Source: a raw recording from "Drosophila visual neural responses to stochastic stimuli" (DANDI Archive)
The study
The authors alter ion channel expression in single cell types of the fly's motion-detection circuit and ask how the timing of their signals relates to the speed tuning of motion detection. Mi1 neurons of the medulla are excitatory inputs to the direction-selective T4 cells, which respond to moving light edges.

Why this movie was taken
It is one of many recordings collected to measure visual responses of single cell types in control and manipulated flies; nobody chose it for what it shows. This is a living female control fly (Mi1_GC6f, no manipulation listed). Mi1 neurons in the optic lobe carry GCaMP6f, which brightens as calcium rises. There is one two-photon fluorescence panel (excitation 930 nm). The session used visual stimuli, but what was shown during this clip, and when, is not stored. The clip is an excerpt (raw frames 7603-8382 of 11577), 0 to 59.69 s in 195 frames, each the average of 4 raw frames. Times assume 13 Hz; the series header says 3 Hz, taken to be an error. Frames appear already motion-corrected, which can leave black margins and jumps. There is 1 px smoothing, fixed contrast and no bleaching correction. Horizontal stripes or uniform flicker are probably stray stimulus light. Scale is not recorded; the picture may be rotated or mirrored.

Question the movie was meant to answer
Does calcium in control Mi1 neurons change over time during a session of visual stimulation, and if so, where and how fast?

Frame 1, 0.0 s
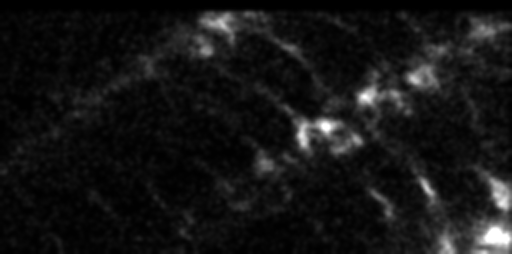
Mi1 neurons repeat once per visual column of the fly's medulla, so each samples a small patch of visual space. From other work, L1 releases glutamate when light dims and Mi1 calcium rises when light brightens. This sign inversion needs the glutamate-gated chloride channel GluClα in the brain as a whole, but Mi1 still responds when it alone lacks GluClα, and GABA receptors contribute too (PMC6845231). Relief from L1 is therefore one part of a distributed disinhibition. Mi1 and Tm3 then make most of the synaptic contacts onto T4 dendrites in layer M10 (PMC5435463), so the speed of Mi1's rise and decay should help set the speeds T4 prefers. GCaMP6f reports the calcium step, more slowly than the voltage itself.

Here the cells' layered anatomy is visible: thin axons cross the neuropil roughly parallel and swell into tufts of arbor lined up in a middle row, with further arbors along the axons on either side. These are probably the M1, M5 and M9/10 arbors, the middle row being M5, though the frame alone cannot fix the order.

GCaMP6f is brightest in one end of the outer row, a few central tufts and the deeper arbors, while neighbouring columns are dim. One frame cannot separate active calcium from differences in indicator level, arbor volume or focal depth, so this is only a baseline. The test is whether individual tufts rise and fall, and whether columns do so together or in turn.

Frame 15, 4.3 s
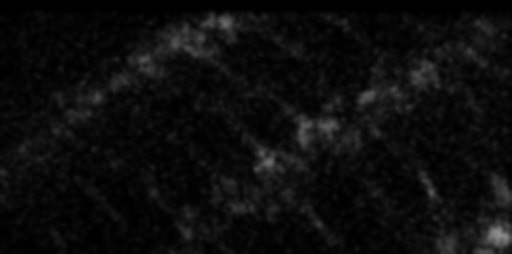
Mi1 calcium is changing on two scales. Across most columns GCaMP6f falls within 0.6 s, recovers by 2.2 s, falls again by 2.8 s, partly recovers at 3.7 s and is low now. Such fast, shared swings would fit many columns seeing the same luminance changes, but small focus shifts or signal-level fluctuations could contribute.

Over these swings, the balance shifts between columns. A tuft next to the central cluster, dim at first, matches it by 2.2 s and outshines it at 3.7 s, while the central tufts make a weaker recovery. Along the outer arbor row, probably M1, activity also extends toward the initially dim columns. The axon leading into the newly active tuft brightens too, as does a segment deeper in the neuropil, so calcium probably rises along much of one Mi1 cell.

A uniform gain change cannot explain this shift. A stimulus passing across neighbouring receptive fields could, though slow drift in depth remains possible.

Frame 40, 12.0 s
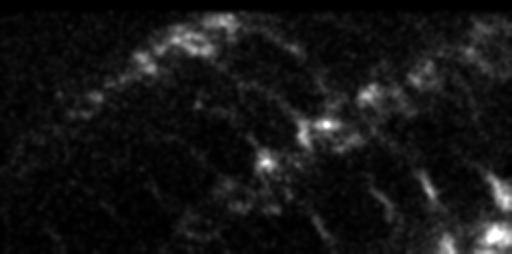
Mi1 calcium rises across most columns, falls, and then returns in different columns at different times. At 5.8 s GCaMP6f is up in the outer arbor row, several middle-row tufts and the axon segments; by 6.8 s nearly all have fallen. The tuft that led earlier and most of the outer row then stay low for about five seconds, but the other columns do not. The deeper arbors more than triple between 6.8 and 7.4 s, with a smaller rise in the nearest middle-row tufts. At 10.2 s the central tufts, their axons and the deeper arbors jump together, the central tufts nearly doubling in one step.

That response has sagged by 11.1 to 11.4 s. At 12.0 s a further pulse raises the central tufts again and now also the tuft that led earlier and much of the outer row, 1.8 s after the central columns first jumped. The farthest columns remain weak.

At 10.2 s the outer row is bright only at the end whose axons run toward the central tufts, consistent with whole Mi1 cells activating column by column. Light probably changed first in the central receptive fields alone and then over both groups. The balance between tufts reverses and then evens out with structures in the same places, which weakens slow depth drift as the cause.

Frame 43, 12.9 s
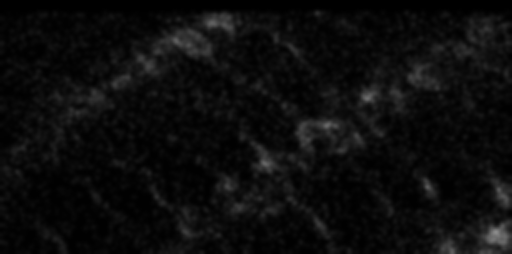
Mi1 calcium falls across nearly all the columns that had just been recruited, so the joint pulse ends much more synchronously than the columns entered it. GCaMP6f drops in the central tufts by 12.3 s, while the outer row largely holds; between 12.3 and 12.6 s both fall sharply, along with the axon segments and deeper arbors, and the decline continues to 12.9 s. Probably the light reaching these columns dimmed: L1 would then release glutamate again, hyperpolarise Mi1 and close its calcium channels, leaving pumps and exchangers to clear the calcium. The sub-second decay suits this, though GCaMP6f unbinding slows what we see.

The farthest columns do not follow. Their thin axons stay as visible as before or become slightly clearer, so a uniform loss of signal cannot explain the fall. The gain is barely beyond these dim axons' ordinary frame-to-frame scatter, so it is poor evidence for late activation there. The deeper arbors remain brightest even now, suggesting a higher resting signal from more indicator or denser arbor.

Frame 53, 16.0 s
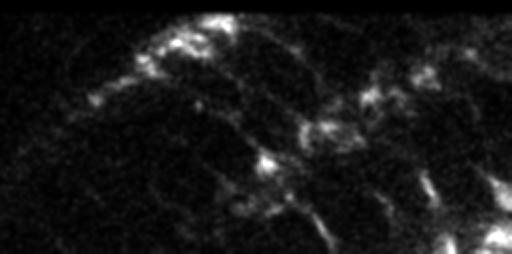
Mi1 calcium falls a little further and then climbs back in two steps, this time across most columns together. GCaMP6f bumps slightly at 13.5 s, reaches its low at 13.8 s, rises by 14.5 s in the outer row, middle tufts and deeper arbors, sags at 15.1 to 15.4 s, then climbs through 15.7 s to a high at 16.0 s, most strongly in the outer row. Unlike the staggered recovery before, no column clearly leads, as expected if light increased over many receptive fields at once and inhibition lifted together. The tuft that led at 3.7 s and its part of the outer row gain most and reach their highest level so far, while the central tufts stay below theirs.

One axon can now be followed from near the outer row into that compact, bright tuft and beyond, supporting calcium entry along a whole cell.

The farthest columns hardly change across the jump: their thin axons and arbors keep the same faint visibility at 13.8 and 16.0 s. They therefore show no opposite response, and their constancy makes a tilt or focus shift a poor explanation for the rise next to them. Light probably did not change much in their receptive fields.

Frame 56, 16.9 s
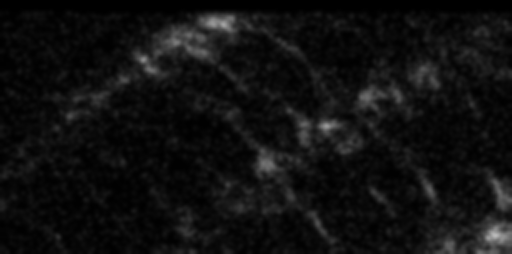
Mi1 calcium holds high for about 0.6 s and then falls across nearly all active columns together, so this rise ends as synchronously as the previous one. GCaMP6f in the compact middle-row tuft peaks near 16.3 s, while the outer row stays strong to 16.6 s. By 16.9 s both have lost nearly half their signal in a single 0.3 s step, as have the deeper arbors and axon segments. The sustained high makes a momentary focus change a poorer explanation for the jump at 16.0 s.

A shared light decrement is the likely cause, with inhibition returning and calcium entry stopping. A loss of about half in 0.3 s corresponds to roughly 2 per second, inside the 1 to 5 per second reported for indicators of this family at 20 °C (PMC5138832). The indicator can therefore follow it without a focus shift, and the arbor outlines stay in place.

The compact tuft's axon fades somewhat less than its arbors, so the arbors probably had the larger calcium transient. The farthest columns remain faint without sharing the drop, as they did not share the rise.

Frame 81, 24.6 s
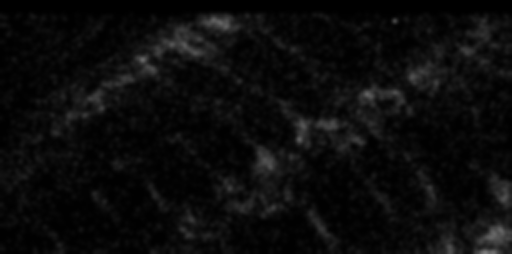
Mi1 columns separate into two groups: the compact column and most of the outer row fall silent for about four seconds while other columns stay active, then both rise together. After a dip at 17.2 s, GCaMP6f builds by 18.2 s in the deeper arbors and the central tufts nearest them; the tuft next to the compact one joins only by 19.1 s. These columns peak near 19.4 s and sag, and all are low at 20.9 s. From 21.5 s the compact column, its axon and the outer row join the central tufts, and all are high at 22.2 s. A brief dip at 22.8 s and a rebound at 23.1 s follow. The compact tuft and outer row stay half-raised to 24.0 s, then fall by 24.6 s, while the central tufts have mostly fallen by 23.4 s.

This repeats the pattern of 6.8 to 12.0 s, when the compact group was also silent through central responses. Light changes probably reached only the central receptive fields first and then both. Opposite behaviour of neighbours rules out shared gain.

The farthest columns again do not take part. The deeper arbors keep about the same edge over the tufts at lows and highs, so they probably hold more indicator or denser arbor as well as active calcium.

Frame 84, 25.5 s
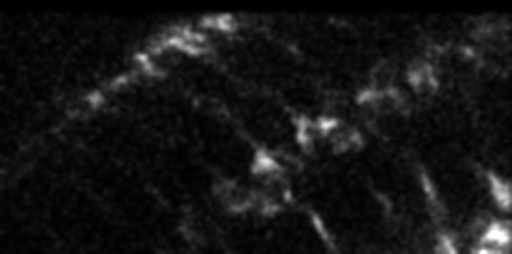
Mi1 calcium finishes its decline and then rises steeply across most columns, with the compact and central tufts now climbing together rather than in turn. GCaMP6f falls to a low at 24.9 s. By 25.2 s both tufts and several deeper axon segments already exceed their 24.6 s level, while much of the outer row has only about regained it; by 25.5 s all are strongly bright. The shared rise suggests that light increased over many receptive fields at once, lifting inhibition and opening calcium channels along whole cells: the compact tuft brightens with the axon leading to it and the segment beyond.

The deeper arbors are again the brightest, but they rise by about the same factor as the tufts. A larger store of indicator or denser arbor therefore explains their edge, with a comparable calcium swing on top of it.

The farthest columns keep their faint outlines unchanged from the low to the peak. A tilt or focus shift large enough to produce this rise should have altered them, so most of it is probably calcium.

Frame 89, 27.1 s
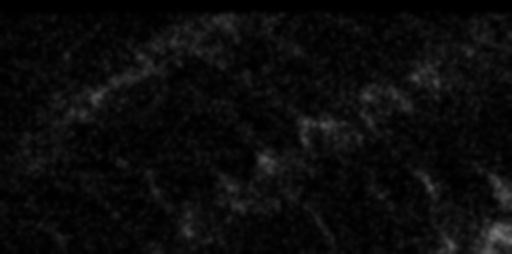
Mi1 calcium holds near its peak to 25.8 s in the outer row and compact tuft and then declines across most columns together over about 1.3 s. GCaMP6f falls sharply in the outer row and compact tuft by 26.2 s, and further in the deeper arbors. Parts of the outer row and one central tuft then nearly hold to 26.5 s, before the active columns sink to a low by 27.1 s. The decline lasts longer than simple GCaMP6f unbinding after a single light-off would need; light probably dimmed in steps or flickered downward, with inhibition returning and calcium entry falling each time. The brief pause is small and could also be noise.

No column clearly leads: the compact tuft weakens more than its central neighbours by 26.5 s, but the difference has largely gone by 27.1 s.

The axon into the central tufts keeps its signal at 25.8 s and can still be traced at 26.8 s, when the compact tuft's axon has nearly faded out. The two columns therefore lose calcium at slightly different speeds. The farthest columns neither clear nor fade through the fall, so a plane shift is not needed to explain it.

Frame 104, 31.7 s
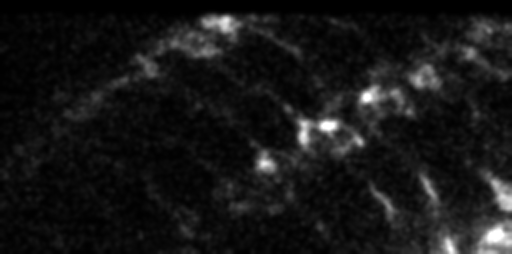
Mi1 calcium reaches a deep low and then returns first in the central columns, while the compact column is silent for the third time. GCaMP6f is weakest at 27.7 s and only slightly higher at 28.6 s. At 29.2 s the central tufts, deeper arbors and axon segments roughly double in one step, then sag by 29.5 s. They climb slowly from about 30 s to 31.4 s, the deeper arbors and the tufts nearest them most, while the compact tuft stays weak and flat and most of the outer row does not respond. At 31.7 s both groups jump together.

The compact group's silences began near 6.8, 17.2 and 27.1 s and ended near 12, 21.5 and 31.7 s, so they recur about every 10 s and last about 5 s. Such regularity is unlikely to come from Mi1 itself; the stimulus probably alternates, with its quiet half still carrying light changes to the central receptive fields.

The outer row gains mainly at the end serving the central columns, so calcium rises in matching parts of the same cells. The farthest columns do not change at the jump, which argues against a tilt.

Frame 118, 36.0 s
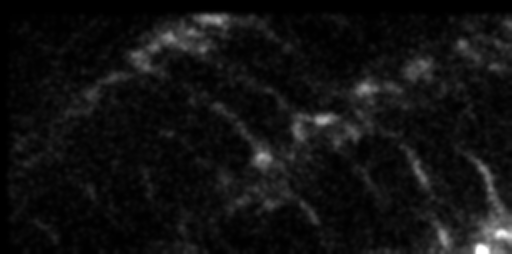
Mi1 calcium stays raised in a run of pulses lasting about a second each, in which the compact group now outdoes the central one. GCaMP6f in the central tufts drops steeply by 32.3 s, while the compact tuft peaks at 32.0 s. By 32.9 s the compact tuft, its deeper segment and much of the outer row are higher than they were at 31.7 s, while the central tufts recover only partly. Most columns dip at 33.5 s and again at 34.5 s, though they stay well above the 27.7 s low. From 34.8 s the outer row, both groups of tufts and the deeper arbors brighten together to a strong peak at 35.7 s, as a shared light increase lifting inhibition would produce.

At 36.0 s tufts, outer row and deeper arbors all lose roughly a third to two fifths of their signal. Brain movement begins at 35.7 s and is largest here: the tufts shift sideways and the deeper arbors and axons change outline. The tufts remain recognisable and fall by similar amounts, so part of the drop is probably calcium, but the deep structures cannot be compared reliably in this frame.

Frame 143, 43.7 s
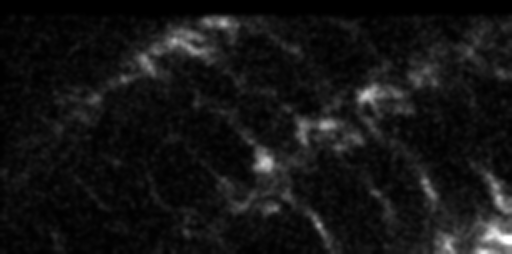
Mi1 calcium collapses in all active columns and then returns in the central columns more than two seconds before the compact group. GCaMP6f has collapsed by 37.2 s and is lowest at 38.5 s. The central tufts, nearby axons and deeper arbors rise from 39.4 s, are strong at 40.0 s and peak at 40.3 s while the compact tuft stays dim. They sag at 40.9 to 41.2 s and recover at 41.5 to 42.2 s. Now the compact tuft and outer row strengthen too, and after a dip at 42.8 s both peak at 43.1 to 43.4 s, along with the compact cell's deeper axon and the arbors beside it. They are still high at 43.7 s, when the central tufts are below their earlier peak.

The compact group's silence again lasted about 5 s and began about 10 s after the last one. The stimulus probably alternates on that period and reaches the central receptive fields in both halves but the compact one in only one. Most of the outer row follows the compact tuft, so many of its visible arbors probably belong to that group; the end that rises with the central tufts is the exception.

The deep axons keep similar outlines from 40.0 s, so a plane shift explains this sequence poorly.

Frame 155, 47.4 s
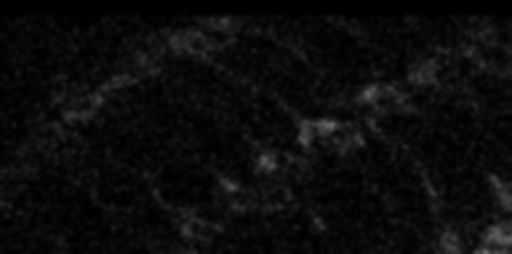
Mi1 calcium pulses about every one to one and a half seconds at a raised level and then collapses in most columns at once. GCaMP6f is high at 44.0 s, falls broadly by 44.3 s, recovers at 44.6 s, dips at 45.2 s and is high again at 46.2 s. The compact tuft, central tufts and outer row move together; the compact tuft stays the brighter of the two groups, and neither regains clear dominance. Light probably flickers over both groups of receptive fields in this half of the cycle.

The high state thins a little by 46.8 s, then nearly everything drops in one step by 47.1 s and is low at 47.4 s, consistent with a shared dimming that restores inhibition. This comes about 10 s after the collapse at 36.9 to 37.2 s, so it fits the end of a stimulus block better than a random fluctuation.

At 46.2 to 46.8 s an axon can be traced from the bright outer row to the central tufts.

One farthest axon and its deep arbor stay visible through the collapse, as does the far end of the outer row. Those columns keep an unchanging resting signal, so the collapse is not a general loss of light or focus.

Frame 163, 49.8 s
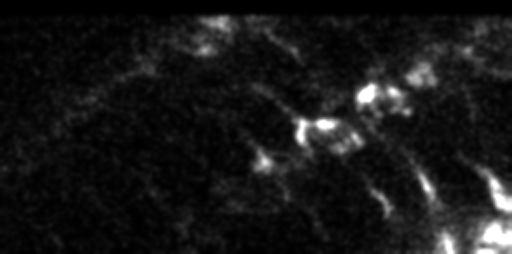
Mi1 calcium stays low in the compact group while the central columns recover weakly and then climb steeply, so the two groups separate again. GCaMP6f rises from 47.7 s in the deeper arbors, their axons and the central tufts, reaching a modest high by 48.3 s. By 48.9 s the central tufts are back at that level while the compact tuft is barely visible. Between 49.2 and 49.8 s the central tufts and deeper arbors more than double, to the brightest level of the recording so far, and the compact tuft catches up only partly. Light probably returned first to the central receptive fields, lifting inhibition there.

The outer row brightens mainly at the end serving the central columns, like the 31.4 to 31.7 s rise, so calcium is again rising in matching parts of the same columns.

The dip at 48.6 s is probably mostly movement: the whole tissue shifts at 48.3 to 48.6 s and even the unresponsive farthest columns lose about a third of their visible structure. They are back by 49.2 s and unchanged at 49.8 s, so the steep rise itself is probably calcium.

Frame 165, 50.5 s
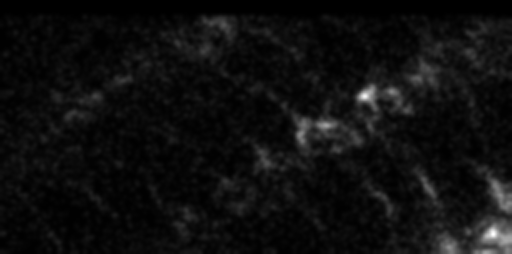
Mi1 calcium falls from its peak across all the active columns together, steeply to 50.2 s and further by 50.5 s, so the staggered rise again ends almost synchronously. GCaMP6f drops in the central tufts, their axon segments and the deeper arbors, which remain the brightest. The compact tuft, still catching up at 49.8 s, also fades at once instead of outlasting its neighbours as it did after 23 s and 32 s. It loses more than half its signal in 0.6 s. A dimming shared by these receptive fields probably cut its response short: inhibition returns, calcium entry stops, and clearance plus GCaMP6f unbinding set the visible decay.

The compact tuft's short appearance falls inside one of its quiet halves, so its column is not blind to the stimulus then; it responds when the central response is strongest.

The farthest columns show no gain as the others fade, so there is no sign of opposite activity there. The central tufts largely keep their shape, so movement alone poorly explains their fall.

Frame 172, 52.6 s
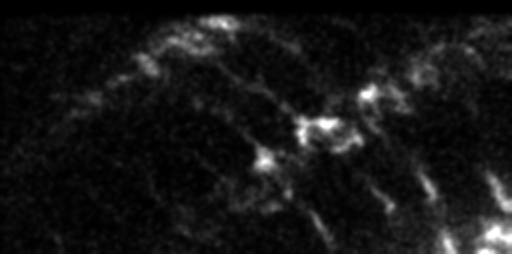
Mi1 calcium bottoms out and is rebuilt in two stages, with the central columns again responding before the compact group. GCaMP6f sinks across nearly all active columns to a low at 51.1 s. At 51.4 s the central tufts, their axons and the deeper arbors roughly double in one step and stay strong at 51.7 s, while the compact tuft rises slightly and is then barely above its low. The central group sags at 52.0 s as the compact tuft begins a steady climb, joined by its deeper axon segment at 52.3 s. By 52.6 s both groups are bright, and the outer row has filled in along its length.

The compact group's return comes about 10 s after its last one near 42 s, and about the same interval after those at 12, 22 and 32 s. The likely cause is a stimulus that alternates on that period, the central receptive fields being lit in both halves.

Opposite changes between 51.7 and 52.0 s, with the central tufts keeping their shape, argue against shared gain or focus. The farthest columns keep the same faint outlines at 51.7 and 52.6 s, so a tilt is not needed for the final step.

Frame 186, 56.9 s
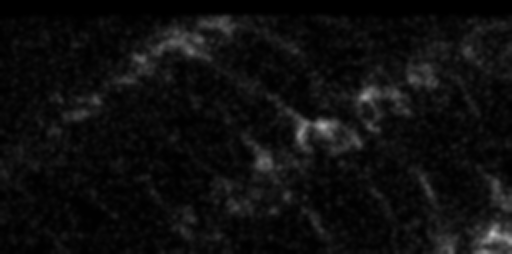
Mi1 calcium stays raised in both groups for about four seconds, dips, peaks twice more and then drops abruptly. GCaMP6f eases from 52.9 s but holds a plateau in the compact tuft to 54.5 s, dips at 54.8 s, and returns by 55.4 s almost to its 52.6 s level in the central tufts, compact tuft, outer row and deeper arbors. It falls by 56.0 s, rises again in the outer row and central tufts at 56.6 s, and loses roughly two fifths everywhere in the single step to 56.9 s. Central and compact columns are now largely in step, so the central columns' earlier lead depends on the stimulus rather than being a fixed delay between cells.

The slow easing outlasts simple GCaMP6f unbinding, so either light flickered at a lower mean or Mi1's response waned under steady light. In other work Mi1's response to a light step is a transient that settles to a sustained plateau (PMC13211874). The abrupt end comes about 10 s after the drop at 47.1 s and probably marks the end of a stimulus block.

The farthest columns show no opposite change. The central tufts keep their outline, so their fall is probably mostly calcium.

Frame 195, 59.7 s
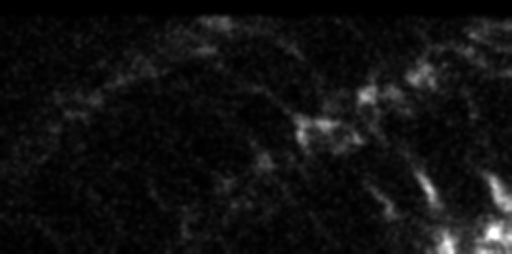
Mi1 calcium falls to another broad low and then rises mainly in the central columns, with the compact group silent again. GCaMP6f drops across most arbors by 57.2 s and stays low to 58.8 s. At 59.1 s the deeper arbors and their axon segments roughly double and the central tufts rise by about half; all sag at 59.4 s and recover by 59.7 s. The outer row brightens only at its central end, and the compact tuft barely changes. Light probably reached only the central receptive fields; the clip ends before any later response could show.

The deeper arbors, probably M9/10, gain most; there, calcium would drive transmitter release onto T4.

Over the minute the compact group has been active near 2-6, 12-17, 22-27, 32-37, 42-47 and 52-57 s and mostly quiet between, a regular cycle of about 10 s with roughly 5 s in each half. Within the shared active halves, both groups pulse together with no measurable lag. Neurons driven by an external timetable would behave like this, so visual drive is the best explanation, but without stimulus times that link stays inferred.

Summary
Mi1 neurons carry light-increment signals, one cell per visual column, to T4. From other work, brightening lifts inhibition onto Mi1. L1's glutamate is part of this, but Mi1 still responds when it alone lacks the receptor GluClα, so the disinhibition is distributed (PMC6845231). GCaMP6f reports the calcium that follows, slowed by its own kinetics.

Over this minute, Mi1 columns fell into three groups. A compact middle-row tuft, its axon and most of the outer row were active near 2-6, 12-17, 22-27, 32-37, 42-47 and 52-57 s and mostly quiet between, a cycle of about 10 s with roughly 5 s in each half. The central columns and deeper arbors joined those active halves but also responded in the quiet ones (7.4, 10.2, 19.4, 29.2, 40.3, 49.8, 51.4, 59.1 s). The farthest columns stayed at a faint, nearly constant level throughout. Active halves ended abruptly in both active groups (16.9, 47.1, 56.9 s).

An alternating stimulus that covers the central receptive fields in both halves, the compact ones mainly in one and the farthest ones hardly at all would explain this. The tissue did not progress to a new state or dim; it kept cycling.

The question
Largely yes. Calcium changes: tufts that keep their shape rise and fall several-fold while columns in the same frame stay flat, which shared gain or focus cannot explain. It changes in all three arbor levels and the axons of active columns, on two time scales: pulses with steps of 0.3-1 s, and the 10 s cycle. Within active halves the two groups move together, with no lag longer than a 0.3 s frame. The staggered onsets of about 2 s arise because only the central columns respond in the quiet half. Two other control Mi1 recordings from this dataset also alternate about 5 s active and 5 s quiet, nearly all their columns together, which points to a shared stimulus timetable.

The movie cannot prove that a stimulus caused the changes, because its timing is missing. Nor can it give true response kinetics: GCaMP6f and 0.3 s averaging shape them, and all times depend on the assumed 13 Hz. Movement matters mainly at 35.7-36.0 and 48.3-48.6 s.

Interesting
1. Central columns respond in the half-cycle when the compact group is nearly silent. Which part of visual space each half stimulates probably decides this; a difference between cells in sensitivity is less likely. Moderately sure. Map each column's receptive field with noise, then replay the two halves of the stimulus with recorded timing.

2. The farthest columns show no clear response and no opposite one. Their receptive fields may lie off the stimulated area, or they may hold too little indicator to show one. Low confidence. Shift the stimulus across the visual field and test whether these columns then respond.

3. The deeper arbors, probably M9/10, more than tripled at 6.8-7.4 s while middle-row tufts rose less. Output arbors might admit more calcium, but the visible parts may belong to different columns. Low confidence. Image single labelled Mi1 cells across layers with a calcium-insensitive red marker and compare with a voltage indicator.

